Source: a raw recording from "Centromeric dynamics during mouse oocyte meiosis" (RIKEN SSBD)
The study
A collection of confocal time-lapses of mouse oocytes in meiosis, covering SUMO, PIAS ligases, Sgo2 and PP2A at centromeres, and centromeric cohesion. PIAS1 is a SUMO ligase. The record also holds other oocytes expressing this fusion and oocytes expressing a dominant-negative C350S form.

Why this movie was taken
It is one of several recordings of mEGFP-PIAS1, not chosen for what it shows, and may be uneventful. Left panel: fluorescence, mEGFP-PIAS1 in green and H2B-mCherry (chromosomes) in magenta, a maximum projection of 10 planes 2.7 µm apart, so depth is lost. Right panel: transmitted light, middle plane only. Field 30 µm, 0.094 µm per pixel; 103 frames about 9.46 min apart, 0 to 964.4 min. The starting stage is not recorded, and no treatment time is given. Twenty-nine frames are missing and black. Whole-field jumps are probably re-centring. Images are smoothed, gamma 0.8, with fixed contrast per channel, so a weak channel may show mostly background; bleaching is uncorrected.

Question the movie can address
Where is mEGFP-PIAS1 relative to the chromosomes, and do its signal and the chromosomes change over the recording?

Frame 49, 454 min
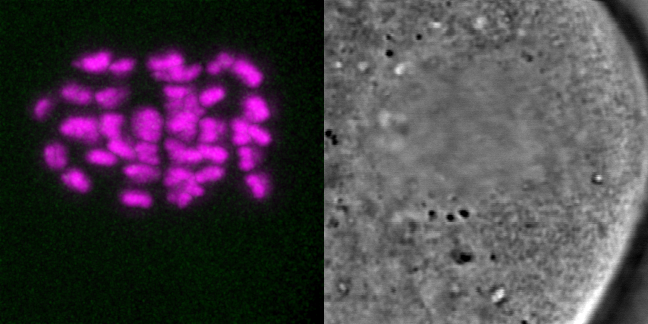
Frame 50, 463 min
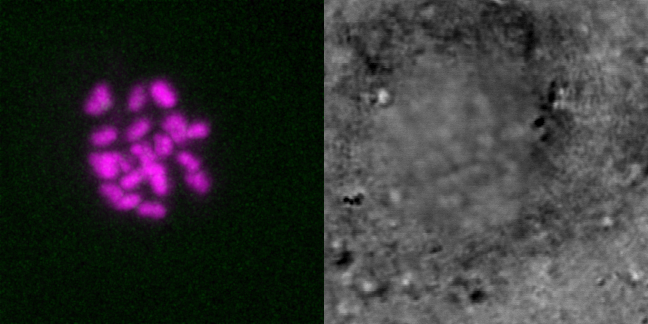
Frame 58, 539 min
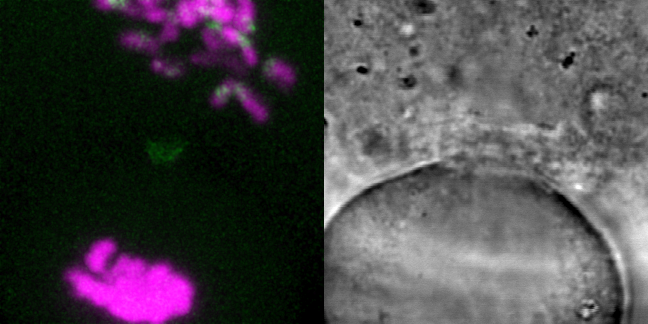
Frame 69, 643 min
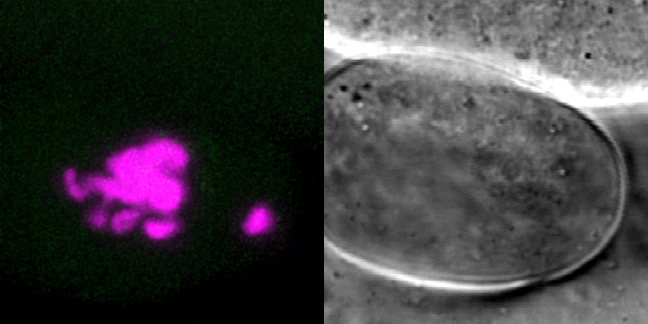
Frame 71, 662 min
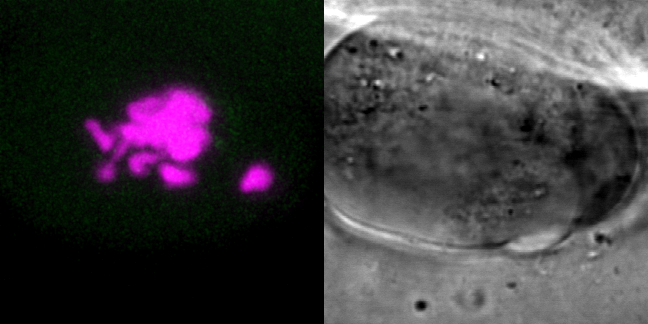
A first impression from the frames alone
MEGFP-PIAS1 collects on a chromatin-free structure that behaves like the spindle midzone and midbody. Seen: a faint crescent at 482 min becomes a patch about 5-6 um across by 492-520 min. It has fine fibrous texture, contains no H2B signal and lies between the two chromosome sets at 520 min. It narrows to under 4 um at the cell boundary by 539 min and flattens into an arc by 577 min. Known: the midzone compacts into a midbody during cytokinesis, and the chromosomal passenger complex and kinesins gather there. Inference: a SUMO ligase thought of mainly as nuclear may be concentrated on central-spindle microtubules when it could modify midzone proteins. The background does not predict this site. An overexpressed fusion could bind there without function. The summary reports that another oocyte with this fusion repeats the patch, which argues against a one-off.

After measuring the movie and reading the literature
Tagged PIAS1 gathers briefly at the division bridge
In two of three mouse egg cells seen dividing, a fluorescent SUMO-attaching enzyme, PIAS1, briefly collected in a small patch between the two separating chromosome sets as the first polar body formed; what it binds there was not tested.

What cannot be tested here comes first: there is no tubulin or midbody marker, no mEGFP-only control, no endogenous PIAS1 stain and no calibrated mutant expression. So the place is inferred from geometry and the cause is open.

When a mouse oocyte completes its first meiotic division, the microtubules between the chromosome sets are squeezed into a midbody as the polar body forms. In oocyte L17, mEGFP-PIAS1 appears in that region. Homologues part at frame 49; a faint crescent appears at frame 52, and a disc 5-5.6 µm long follows at frames 53-56, at 4-6 times local background. H2B inside equals its surroundings in those frames. By frames 58-59 it is about 3.4 µm long and on the oocyte-polar body boundary; it then sits at or just inside the polar-body side and is near noise at frame 62. In frames 58-61 H2B inside is above its ring, so the later patch is not proven chromatin-free.

L13 shows a rounder disc, 4.4 x 3.6 µm, that shrinks within a few frames. L15 divides but fails the same test and has lagging chromosomes; L14 never divides. The count is 2 of 3 dividing wild-type oocytes. No patch was detected in two C350S oocytes, but 2 of 3 against 0 of 2 is compatible with chance, their scores overlap weak wild-type patches, and that form is not enriched on chromosomes either. SUMO dependence is not shown.

Could the processing make it? Maximum projection cannot create the signal, but it hides depth: the patch might lie above or below the line joining the sets, and transmitted light shows only the middle plane. Overlap in projection may explain the late H2B. Gamma and fixed scaling distort ratios and hamper comparison between movies. Missing frames 55 and 57 leave gaps in the compaction. No averaging over time was used.

The simplest reading is that the expressed ligase joins, or sticks to, the late central spindle and midbody. The delay of about 28 min (L17) and 57 min (L13) suggests telophase. Worm oocytes give the nearest precedent: tagged GEI-17, the PIAS orthologue, reaches the midzone, peaking in early anaphase. SUMO-1 is cited between segregating mouse chromosomes, though SUMO-2/3 is reported only on chromosomes. What remains new is PIAS1 at this site in a mammalian oocyte, in two cells, and the unread source paper's Fig. S2C may already show it.

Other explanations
1) Overexpressed fusion sticking to a dense midbody, or an aggregate: about 0.25, not excluded without an mEGFP-only control. For: bright green blobs form later in this oocyte's dying polar body. Against an aggregate: same stage and place in L13, and transient. 2) Lagging chromosome or chromatin thread loaded with PIAS1: below 0.05 for L17 frames 53-56 and L13 frames 53-55, where H2B is flat. Not excluded later: H2B is raised in L17 frames 58-61, a chromatin piece lies 0.1-0.4 µm from the fading L13 patch at frames 57-59, and L15 has lagging chromosomes and green threads. 3) Membrane, vesicle or cortical pool at the furrow: about 0.15. Depth is lost, so its distance from the membrane before frame 56 is unknown. 4) Noise, bleed-through or splicing: below 0.02 for frames 53-59. 5) C350S absence due to sensitivity: about 0.35. In C350S frames after anaphase scores are 0.4-1.1, which overlaps weak wild-type patches (1.03 at L17 frame 52, 1.19 at frame 62, 0.80 at L13 frame 57); only patches as strong as the wild-type peak (2.5-3.7) are excluded. A synthetic patch of twice background scored about 1.8 at the median but fell to 0.51 in one L18 frame. The midzone was not independently located in those movies. The C350S fusion is also not enriched on chromosomes, so any failure may be general.

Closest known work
Nearest: PMC5222697 (opened in passages). C. elegans oocytes: endogenous GFP-tagged GEI-17, the PIAS orthologue, moves from the midbivalent ring to the spindle midzone and fades by late anaphase. Same: PIAS-type ligase, female meiosis I, midzone. Differs: worm, earlier, no midbody stage. It also cites Wang 2010 (not opened): SUMO-1 between segregating chromosomes in mouse anaphase I. PMC6679583 (opened in passages): GFP::GEI-17 and SUMO peak in early anaphase I and help place BUB-1 and CLS-2. PMC4268692 (opened in passages): midzone SUMO in worm embryos needs GEI-17. PMC11496499 (opened in passages): mouse anaphase I, Aurora B at the midzone but SUMO-2/3 only on chromosomes. PMC1762334 (abstract only): PIASgamma in human sister separation. Left as new: PIAS1 (as an expressed fusion) at this site in a mammalian oocyte, and its late timing; neither was found in checks.

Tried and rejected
Fibrous texture as evidence of microtubules: rejected, near noise. Chromatin as the cause: rejected only for L17 frames 53-56 and L13 frames 53-55. L15 as a replicate: not counted, it fails the same test, has lagging chromosomes and missing frames. L14 as a negative: rejected, no anaphase. C350S as proof of SUMO dependence: rejected, small numbers and overlapping scores. First script failed on a missing module. High C350S L26 scores at frames 44-47 (1.83-2.70 where background is about 9) are in the range of a real patch; set aside as noise because the green view shows none. L15 scores at frames 69-75 (up to 2.76) are green threads or spots at chromosomes.

